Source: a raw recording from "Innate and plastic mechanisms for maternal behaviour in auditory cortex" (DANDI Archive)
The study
Mouse pups away from the nest emit ultrasonic distress calls. The authors imaged calcium in excitatory or inhibitory neurons of the auditory cortex of female mice during tones, recorded pup calls and calls morphed in tempo, to ask how much of the cortex's sensitivity to pup calls is innate and how experience with pups and oxytocin shape it.

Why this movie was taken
It is one recording of many, collected to compare sound responses between cell types and stages of pup experience; it was not chosen for what it shows and may be uneventful. Mouse NV41 (C57BL/6), a pup-naive virgin female, is at baseline, before co-housing with a mother and litter. Single grey panel: in vivo two-photon imaging of a calcium indicator (not named) in inhibitory neurons; a cell brightens as calcium rises with firing. Pup calls with changed inter-syllable intervals were played, but sound times are not stored. The session label includes 61f, listed in the metadata as a prototype call. The clip is an excerpt (raw frames 506-739 of 820), 228 frames over 58.11 s, about 0.26 s apart. A 7-frame (1.8 s) running mean and spatial smoothing blur fast events; fine flickering grain is photon noise. Contrast is fixed within the clip. No motion or bleaching correction; the picture may be rotated or mirrored. Scale not recorded.

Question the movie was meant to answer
Do inhibitory neurons in a naive female's auditory cortex change brightness while morphed pup calls are played, and which cells, when and how strongly?

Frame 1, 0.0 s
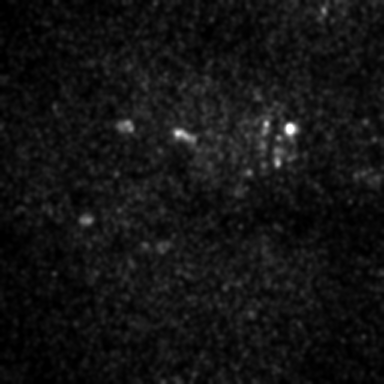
Inhibitory neurons of the auditory cortex, the sparse GABA-releasing minority, are what this recording follows in a mouse that has never cared for pups. In auditory cortex generally, sound arriving through the thalamus excites pyramidal cells and several interneuron classes, and the interneurons' GABA limits how strongly, how long and how selectively the network responds. Firing opens voltage-gated calcium channels, calcium binds the indicator, and the cell brightens, then fades over roughly a second or more as pumps clear the calcium. Pup calls with altered syllable spacing test whether this inhibition is already sensitive to call tempo before maternal experience.

At this moment only a few labelled structures stand above a dark, grainy background, as expected when the indicator is confined to scattered interneurons. One compact body is by far the brightest; beside it lies a cluster of small spots, probably dendrites or axonal swellings cut by the optical plane. A short, bent structure looks more like a process, or a soma with its proximal dendrite, and several rounded, dimmer bodies are probably somata. A single frame cannot separate high calcium from heavy indicator expression, or, for the brightest body, from an unhealthy, calcium-loaded cell, so this is a starting level, not yet evidence of a response to sound.

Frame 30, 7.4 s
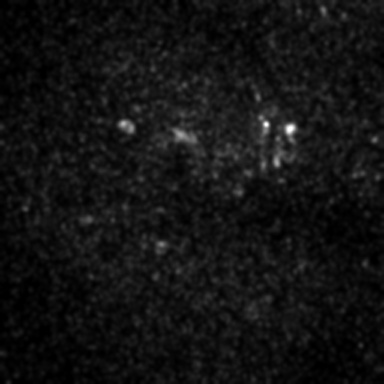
Several labelled interneurons brighten together over the first five seconds and then part company. The lower spots of the cluster swell to nearly three times their starting signal by about 4.9 s, and the lone soma on the far side gains roughly 60%, with a faint process, probably a dendrite, showing beside it. Both collapse by about 7 s, the soma to about half its starting level. The brightest body dips by about 40% near 3 s, recovers by 5-6 s and then falls again. Shared excitatory input could fire these cells together, with calcium pumped out over the next second or two.

Other cells do not follow. The soma nearest the bent structure stays level until about 5 s and peaks only near 6.4 s, while the bent structure dims by about a third over six seconds, a pace that would also suit calcium clearing after earlier firing. General bleaching would not produce such mixed directions, and the field barely moves sideways. A slight focal shift could still contribute, especially at the end, when one soma fades just as another sharpens and the bent structure blurs. Without sound times, none of this can be assigned to pup calls rather than spontaneous firing.

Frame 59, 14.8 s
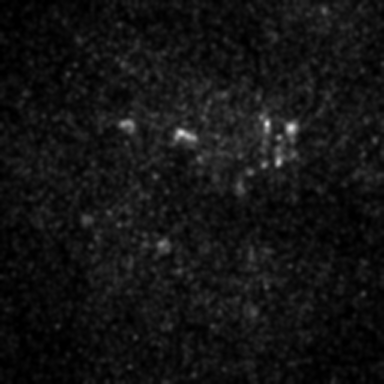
The bent structure recovers while the soma nearest it fades, the reverse of the earlier interval, and tissue movement now looks at least as likely a cause as firing. The bent structure goes from broad and blurred to narrow and crisp by about 9-10 s, regaining most of its starting signal, then holds that level to 14.8 s. Its neighbour loses its filled, round outline, looks ring-like near 11 s and ends as a partial cap, as if the plane now cuts a different level of the cell; many calcium indicators are kept out of the nucleus, which would explain the ring. Between about 10.3 and 12 s the whole field also slips sideways by roughly an eighth of a soma width, so the brain did move. The earlier reading of the bent structure's dimming as calcium clearance is therefore weaker.

From about 11 s, a faint beaded trail leads from the cluster toward a dim body, probably an interneuron's neurite coming into the plane. Before the slip, the cluster's upper spot brightens to a peak near 8.7 s and the lower soma gains about half its signal by 8.4 s, holding it until about 12 s. The brightest body rises briefly near 13.3 s and falls back. These are modest, separate changes, so no clear sound response emerges.

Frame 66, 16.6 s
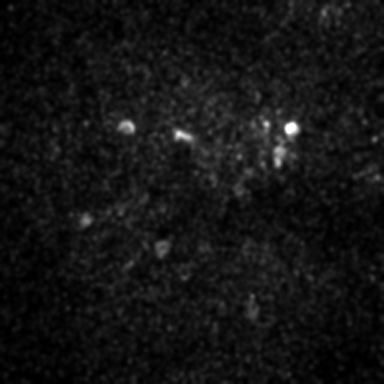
The brain probably shifted a little in depth here, so the plane now cuts these interneurons at a different level. Between about 15.4 and 16.1 s, several cells change shape together. The soma beside the bent structure goes from a partial cap to a rounder outline with a bright rim, the lower soma broadens into a ring-like profile, and the cluster's upper spots give way to a broader body, perhaps a soma. Meanwhile the beaded neurite weakens and the bent structure narrows. Calcium entry alone would not redraw outlines or exchange a process for a cell body.

The brightest body is the strongest candidate for real firing: it climbs clearly above its earlier level and holds there to 16.6 s. Yet it rises in step with the shape changes, so better focus could explain much of it. The averaging also hides how abrupt its onset was. A call could have driven firing, or startled the mouse into moving, but without sound times neither can be tested.

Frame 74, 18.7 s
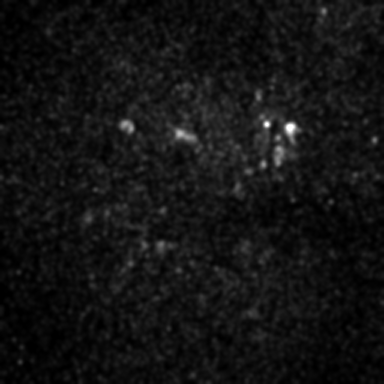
The cluster's broader body, the probable soma, reaches a peak of its own at about 17.7 s, roughly twice its level at 16.1 s, and loses nearly half of that by 18.7 s. Its timing is separate: the soma beside the bent structure, the far-side soma below it and the brightest body have already reached their highest levels by about 17 s. A short burst of firing followed by calcium clearance could give such a cell-specific rise and fall.

The brain may also be drifting back toward the depth it held before the shift near 15.4 s, so that the plane passes through fine neurites and misses several bodies. The two far-side somata and the dim cell farthest below fade over the interval. As the broader body dims, the cluster resolves into small spots, the uppermost becoming compact and bright, and the beaded neurite partly returns. The bent structure softens and dims. The brightest body shrinks and loses some signal while a thin tail, probably a proximal dendrite, emerges from it by 18.4 s; clearance would not by itself reveal a process, so my earlier case for real firing in this cell is weaker. Nothing here isolates a response of these interneurons to pup calls.

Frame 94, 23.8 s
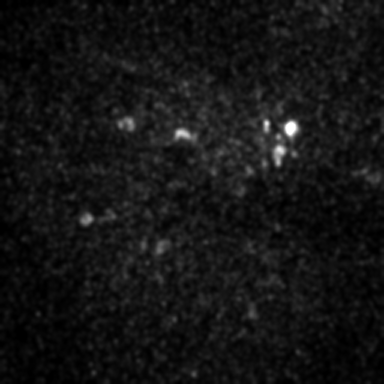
The interneurons change slowly and separately until about 22 s, then several brighten together by 23.8 s. At first the soma nearest the bent structure keeps fading, losing about a third of its signal by 20.5 s, and the brightest body dips until about 20.2 s and then climbs gradually. From about 22.5 s the cluster's lower spots condense into a soma-like body with twice the signal, the far-side soma below the bent structure's neighbour more than doubles and shows a thin process, probably a dendrite, and the bent structure tightens into an arc. The brightest body fills out and its tail shortens.

A spiking interneuron can raise calcium in both soma and proximal dendrite, so shared firing could produce much of this. Movement contributes too, because the whole field slips slightly sideways between 22.5 and 23.8 s, and a small spot beyond the brightest body disappears while a diffuse patch appears near it, which calcium entry alone would not explain.

The lower soma behaves differently: it rounds up and brightens by about half at 20.5-21.5 s, when no other cell rises sharply, then becomes more diffuse. That makes it a weak candidate for cell-specific activity, though not demonstrably a response to a pup call.

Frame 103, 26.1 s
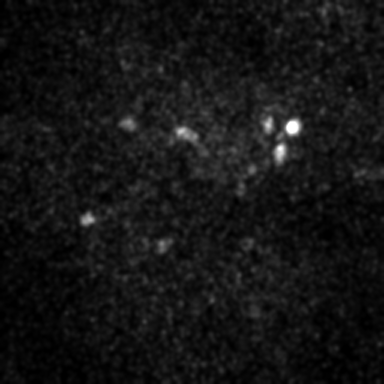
The lower part of the cluster now looks like a single interneuron soma rather than the separate dendritic or axonal spots I first proposed. Its two lobes merge and brighten to a peak near 25.1 s as one oval body, which softens and dims by about a fifth at 26.1 s. The far-side soma rises with it, gaining about 70% to its own peak near 25.1 s, and also dims by 26.1 s. Two well-separated somata rising and falling in step, while the bent structure holds its arc and the lower soma changes little, make shared firing plausible. A small depth shift could account for part of it, as the merging outline allows.

Movement better explains what follows. From about 25.6 s the whole field begins to slide sideways, the bent structure straightens and extends a faint tail toward the cluster, the far-side soma has lost its process, and the cluster's upper spot broadens. The beaded neurite reappears at 25.1-25.6 s, running close to the newly defined soma; it is probably that cell's dendrite or axon, though continuity is not certain. The brightest body is at the display's ceiling, which could hide small calcium changes.

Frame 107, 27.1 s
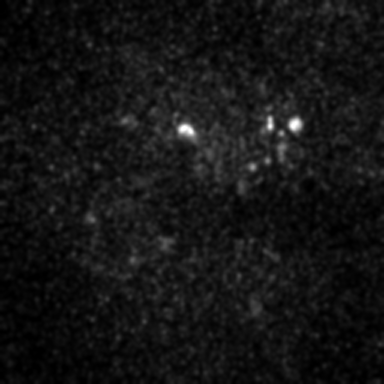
The brain moves, carrying the imaging plane off several interneuron bodies and onto finer processes. By 27.1 s the whole field has slid about a quarter of a soma width from its place at 25.6 s, far more than earlier in the clip. Between 26.1 and 27.1 s the lower far-side soma and the oval body in the cluster lose more than half their signal and the upper far-side soma dims with them. Meanwhile the cluster's upper spot narrows into a crisp pair of beads, and the neurite beside it resolves into separate swellings, probably axonal or dendritic varicosities. The oval body thins to a streak as it dims, so this fall is probably loss of the soma from the plane rather than calcium clearance alone.

The bent structure does the opposite, brightening steadily into a compact arc that just reaches the display's ceiling by 27.1 s, above any level it has shown before. Firing could contribute, since a startled or moving mouse can recruit cortical interneurons, but the rise keeps pace with the sideways slide, so a deeper cut through this cell explains it at least as well. A pup-call response remains unproven.

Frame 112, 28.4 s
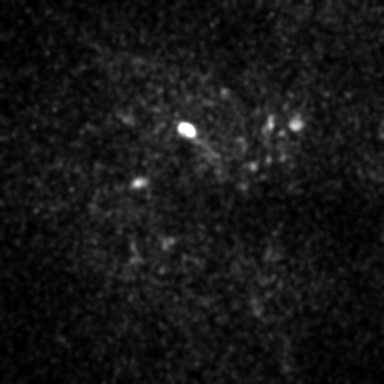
The bent structure now reads as an interneuron soma with a proximal dendrite, one of my first two readings, and tissue movement has probably carried the plane into it. Its arc fills into a solid oval, its centre at the display's ceiling throughout, while a faint straight process extends from it toward the cluster. The field goes on sliding until about 28 s, to roughly a third of a soma width from its place at 25.6 s. Over the same second the brightest body loses about 40% of its signal and drops below the ceiling, and the oval soma and lower far-side soma sink almost into the background.

A second compact body, barely visible at 27.4 s on the side away from the cluster, brightens steadily to 28.4 s. It could be another interneuron joining in, but a soma entering the plane is more likely: in another recording of this same field, that body appears only when the tissue shifts in the same direction, and the arc fills then too. Spikes could still add calcium to both cells and to the dendrite, and arousal that moves the mouse could drive them, so firing is not excluded. Neither rise can be tied to a pup call.

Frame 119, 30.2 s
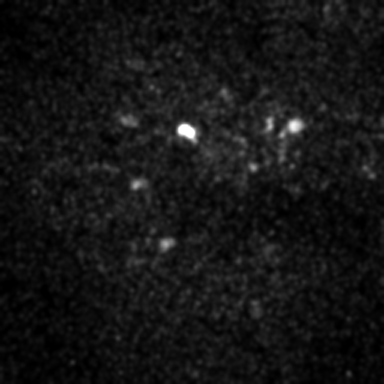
The interneuron with the dendrite begins to lose signal, although most of its soma still sits at the display's ceiling and could hide how much. The saturated area is largest near 28.9 s and shrinks by about a fifth by 30.2 s. Its dendrite becomes diffuse from about 28.7 s and is nearly gone by 30.2 s, leaving only a short stub at the soma. Thin dendrites generally clear calcium faster than somata because they have more membrane, and therefore more pumps, per volume, so this order suits decay after firing. The second compact body peaks near 28.9 s and loses half its signal by about 30.2 s.

A changing depth competes strongly, because the field is only just past its greatest sideways displacement and other cells change in opposite directions. A body beyond the second one, the lower soma, becomes brighter and more compact, a faint soma on the dendrite-bearing cell's far side firms up, the formerly brightest body begins to recover, and the lower far-side soma stays lost. Near the formerly brightest body, scattered beads align into a chain reaching toward it. That neurite may belong to this cell rather than to the oval soma, as I suggested earlier. No pup-call response can be assigned.

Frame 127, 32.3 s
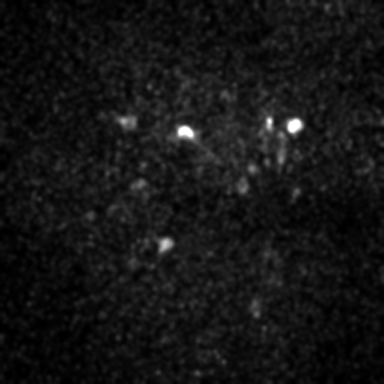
The brain starts to slide back, and depth change again explains these interneurons better than a shared calcium event. The dendrite-bearing soma shrinks from a filled oval to an arc, mostly after 31.5 s as the field begins its return, yet its straight dendrite reappears at 32.0-32.3 s. Calcium clearance could dim the soma but would not bring back the dendrite as the soma fades, so the dendrite's earlier disappearance is weaker evidence of post-firing decay than I suggested.

Just below the cluster, a small rounded profile emerges from about 31.0 s and looks faintly ring-like by 31.5 s, probably a soma with indicator excluded from its nucleus coming into the plane. The beaded neurite meanwhile merges into a more continuous streak.

The formerly brightest body regains the display's ceiling by about 30.5 s and keeps filling out. The lower soma gains about 40% by 32.3 s while the second compact body fades. Firing in the two brightening cells is possible, but the cluster's upper spot sharpens in step with them, as refocusing would predict. These mixed changes reveal no distinct response to pup calls.

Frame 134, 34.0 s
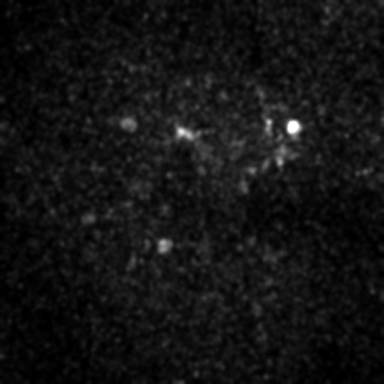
The lower soma reaches its highest level so far, about 33.0 s, while the dendrite-bearing interneuron loses signal; both happen as the brain slides most of the way back. The lower soma had been climbing for several seconds, peaks at about three times its level before the displacement, then dims by about a quarter by 34.0 s and becomes rounder. Firing followed by clearance could give that shape, but so could a plane sweeping through its centre.

The dendrite-bearing soma falls from the display's ceiling to a narrow, two-lobed streak, with the decline steady from 32.5 to 33.5 s and slower afterwards. A decay over about a second would suit calcium extrusion, but the cell also changes form: its straight dendrite is lost by about 33.3 s, and thin processes then appear at either end of the soma, first on the far side, then toward the cluster by 33.8-34.0 s. These are probably other proximal dendrites, and their emergence as the soma dims favours a depth shift.

Other cells agree. The soma nearest it rounds into a smooth disc, and the second compact body below fades into the background. Near the cluster, the continuous streak breaks into beads that line up toward the small ring-like profile, possibly one neurite. The saturated body stays uninformative, and no pup-call response stands out.

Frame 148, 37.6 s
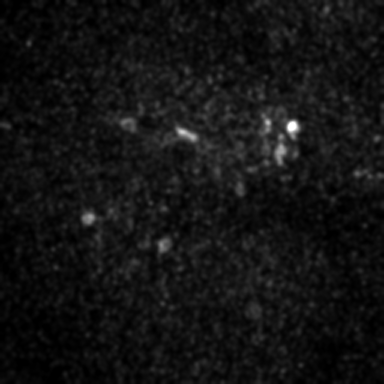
The interneuron farthest from the cluster, the lower of the two far-side somata, recovers slowly and then brightens in place into a compact, round body, a candidate for firing. It creeps up until about 36 s and then nearly doubles by 37.6 s, as calcium building up over repeated spikes and blurred by the averaging might look.

It does not rise alone. The saturated body shrinks by about a third and shows its tail until about 36.4 s, then recovers as the far-side soma climbs. In the cluster, a briefly ring-like profile fills into an elongated soma with about half as much signal again over the same second. The three cells could share excitatory input, or one small depth change could favour them all.

The large displacement is over, since the field has come back to within about a tenth of a soma width of its earlier place, but smaller shape changes suggest that the plane still wanders. The soma nearest the dendrite-bearing cell goes from a disc to a partial ring, and that cell loses its stubs, dims, then sharpens into a straight rod, perhaps the edge of its soma or a proximal dendrite, while the beaded neurite fades. The brightening cannot be tied to a pup call.

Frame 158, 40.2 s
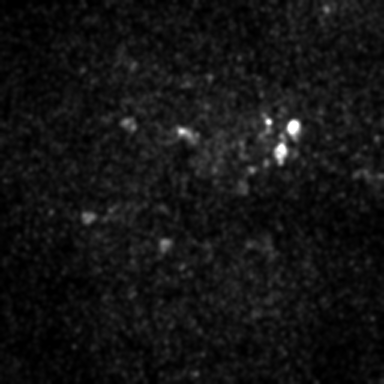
The oval interneuron in the cluster shows the strongest rise of this interval, and firing is a good candidate for it. Its soma dips until about 38.9 s, then almost triples by 40.2 s, reaching the display's ceiling by about 39.7 s. A burst of spikes would fit, since the averaging stretches even an abrupt calcium entry into a ramp of this length. The field shifts sideways only slightly, and the dim background between the cells keeps its pattern, so no displacement like that near 28 s accompanies the rise.

A small depth change could still add to it, because other cells alter over the same second. The saturated body swells, the cluster's upper spot tightens into a bead, the rod of the dendrite-bearing cell curves into an arc with a fading end, and the dim cell farthest below disappears. A partly similar arrangement accompanied this soma's brightening at 23.8-25.1 s, but the lower far-side soma peaked with it then and falls here, so the plane has not simply returned.

That far-side soma loses about a quarter of its peak near 38 s, compatible with calcium clearance. Its outline also flattens and a faint neurite appears beside it, so my case for firing there is weaker. No pup-call response can be assigned.

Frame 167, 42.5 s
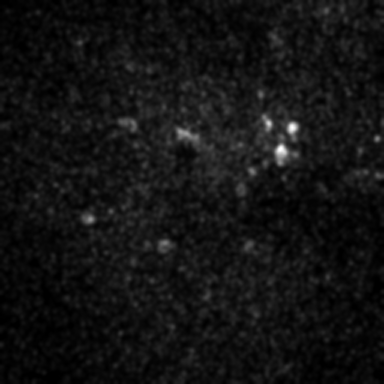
The oval interneuron in the cluster is probably past its peak, and its saturated neighbour is losing signal with it. The oval soma fills out to about 41.0 s, then dims gradually. The neighbour shrinks throughout and falls clearly below the display's ceiling by 42.5 s, so it can again be compared with other cells. Parallel declines over one to two seconds would suit calcium being pumped out after shared firing.

Depth drift remains the stronger explanation, because structure changes too. From about 41.5 s small spots appear beside the oval soma and above the cluster, probably neurites, while the cluster's upper bead stretches into a short process. The dendrite-bearing cell dims from an arc to a thin streak, its neighbour opens into a partial rim, and the lower soma and the small profile below the cluster look more ring-like, as nuclei sliced at a new level would. The lower far-side soma barely changes, which argues against uniform dimming. No pup-call response stands out.

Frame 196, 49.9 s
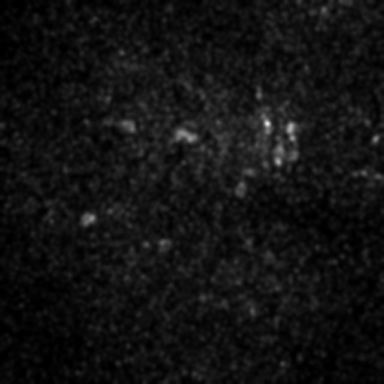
The lower far-side interneuron gives the clearest candidate for real firing so far. Its soma doubles between 42.5 and 44.5 s, peaks near 45 s and is back to its starting level by about 47.6 s. A thin process, probably a dendrite, brightens with it and is largely lost by 46.8 s. Soma and dendrite rising and falling together suits spikes admitting calcium that is then cleared, and the dendrite-bearing cell and the small ring-like soma change little meanwhile. The field hardly moves. A local tilt could still reveal both parts at once.

The brightest body also regains the display's ceiling by about 43.0 s, so my view that it was past its peak at 42.5 s was premature. It holds until about 46.5 s, when the far-side cell is already fading.

Then the cluster dims strongly. The brightest body loses about 60% of its signal between 46 and 49.2 s and breaks into beads along its tail, and the oval soma falls to about a third, becoming a hollow outline with a bright lower spot, as the cluster's upper spot sharpens. Calcium clearing after sustained firing could contribute, because the dim background keeps its pattern and the far-side soma rises slightly again near 49.2 s while both still fall. The changed outlines keep a small depth shift in play. No link to pup calls can be made.

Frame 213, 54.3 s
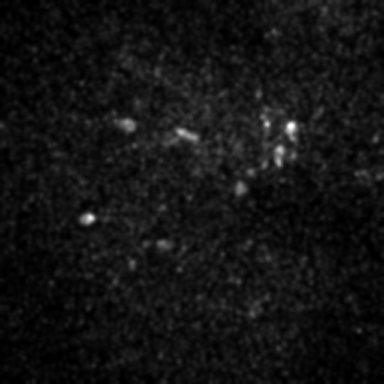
Several interneurons brighten together late in this interval, and shared firing explains this at least as well as a change of depth. The lower far-side soma first fades until about 52 s, then nearly triples in place, compact and close to the display's ceiling by 54.3 s. A run of spikes, stretched by the averaging, could produce that rise.

Over the same two seconds the beaded body gathers into a compact soma with about twice its signal, the oval soma's hollow outline fills, and the upper far-side soma brightens by about half. The small profile goes from a ring at 50.7 s, through near disappearance, to a solid disc that more than doubles its signal between 53.0 and 54.3 s. The field stays in place, the dim background keeps its pattern and the lower soma hardly changes, so no general displacement drives these rises. The filled ring still argues for some movement, since firing would not readily fill a nucleus that excludes the indicator, whereas a slice through a different level of the soma would. The dendrite-bearing cell straightens into a rod, peaks near 53.5 s, then dims as a faint side process appears.

The far-side soma and brightest body also rose together near 23.8 and 43.8 s. Shared input could couple them, or a small recurring depth shift could. No pup-call response can be assigned.

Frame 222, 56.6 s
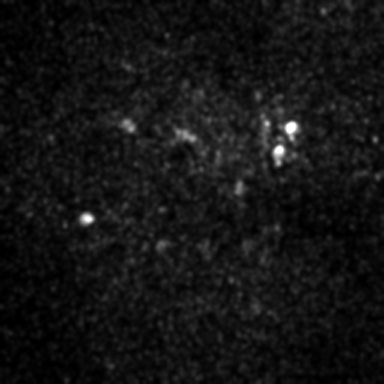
The oval interneuron in the cluster is the main candidate for firing here. Its soma starts to brighten at about 55.0-55.3 s, climbs fastest by 55.8 s and reaches the display's ceiling by about 55.6-56.3 s. The short stub below it, probably a proximal dendrite, stays in place. The brightest body beside it also fills out, slightly earlier, and keeps its tail. The lower far-side soma rises with them by a further 30% to a peak near 56.3 s, touching the ceiling. Because the cluster cells retain their attachments and the field stays in place, calcium entry is more plausible than when processes were appearing or vanishing. Nearby interneurons could be coupled electrically, whereas shared excitatory input would better suit the distant soma. The averaging is too coarse to tell which fired first.

A small depth shift still competes. The dendrite-bearing cell loses its side process and frays, the small profile below the cluster narrows, and the lower soma fades. The cluster pair also brightened together near 40.2 s, then dimmed as structures changed. No pup-call response can be assigned.

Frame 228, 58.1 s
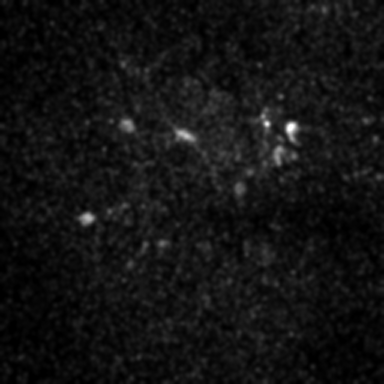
The three interneurons that had brightened together lose signal together as the clip ends. The oval soma stays near the display's ceiling until about 57.1 s, then falls by more than half within a second to a dim, arched outline. The lower far-side soma drops by about 30% and the brightest body by less than a fifth. Calcium clearance after shared firing could be that fast, and the ceiling may have hidden a darker nucleus in the oval soma until it dimmed.

Their surroundings change too, so a small depth shift still competes. The brightest body narrows as its tail lengthens, the cluster's upper spot sharpens into beads, and the small profile below rounds into a disc. The dendrite-bearing cell firms into a rod with faint processes extending from it, and a faint neurite appears beside the lower far-side soma. The hollow soma and beads recall 49.9 s, but the brightest body was then less than half as bright, so the match is only partial.

Over the clip, the great rise of the dendrite-bearing cell near 28 s came with clear tissue displacement, whereas the repeated rises of the oval and far-side somata mostly did not and are the better candidate calcium events. Without sound times, their sensitivity to call tempo stays unresolved.

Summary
Cortical interneurons release GABA, which limits how strongly, how long and how selectively pyramidal cells respond to sound. Firing admits calcium and brightens the indicator, and calcium clearance dims it. In this naive female, scattered interneurons rose and fell repeatedly, some together. The oval interneuron in the cluster peaked near 4.9, 17.7, 25, 41 and 56.5 s, and the lower far-side soma near 4.9, 25, 38, 45 and 56.3 s, so three of these rises were shared; the brightest body often rose with them. Most occurred while the field was nearly still, although a small depth shift could escape notice, and outlines of some cells did change. One large movement stands out. From about 25.6 s the brain slid sideways, reached roughly a third of a soma width near 28 s and had largely returned by 34 s. During it the oval and lower far-side somata vanished, a second compact body appeared, and the dendrite-bearing interneuron filled to the display's ceiling from 27.1 s before shrinking to a streak by 34.0 s. The lower soma peaked at 33.0 s as the tissue returned.

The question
The movie answers this partly for brightness and not at all for sound. Several interneurons clearly change brightness, by two- to fivefold in the oval and lower far-side somata, but saturation prevents ranking the peaks. The candidates most compatible with firing are the lower far-side soma and its dendrite at 43-47 s, the oval soma at 39-41 s, and the two together at 55-57 s. The 26-34 s changes are the least trustworthy, because they follow tissue displacement. Without sound times, neither responsiveness to morphed pup calls nor its absence can be concluded.

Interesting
1. The dendrite-bearing interneuron's largest rise accompanies tissue displacement. In another recording of the same field, the second compact body appears only during two shifts in the same direction, with the dendrite-bearing cell filling too, so somata entering the plane is the likelier cause. Axial shifts of several microns do occur in behaving mice [PMC7318612]. The mouse may also have moved, and movement activates VIP interneurons in auditory cortex [PMC6751373]; the displacement is fairly certain, recruitment is not. Motion-corrected volumetric imaging with a calcium-independent red marker and running or face tracking would separate them.

2. The oval soma and the distant lower far-side soma rise together near 5, 25 and 56 s, often with the bright body. Shared input is a plausible cause, and gap junctions, which couple cortical interneurons [PMC5511827], could help bind the adjacent pair (low to moderate confidence). A small recurring depth shift remains possible. Fast imaging corrected with the red marker, followed by paired patch recordings, would test coupling.

3. The brightest body does not stay constant: it loses about 60% of its signal by 49-52 s, shows a beaded tail, and then recovers. Such swings suit an active, strongly expressing interneuron better than a stressed cell permanently loaded with calcium, and beading may be normal varicosities (low confidence). Depth stacks, repeated imaging over days, and checking for nuclear indicator filling would help distinguish these.

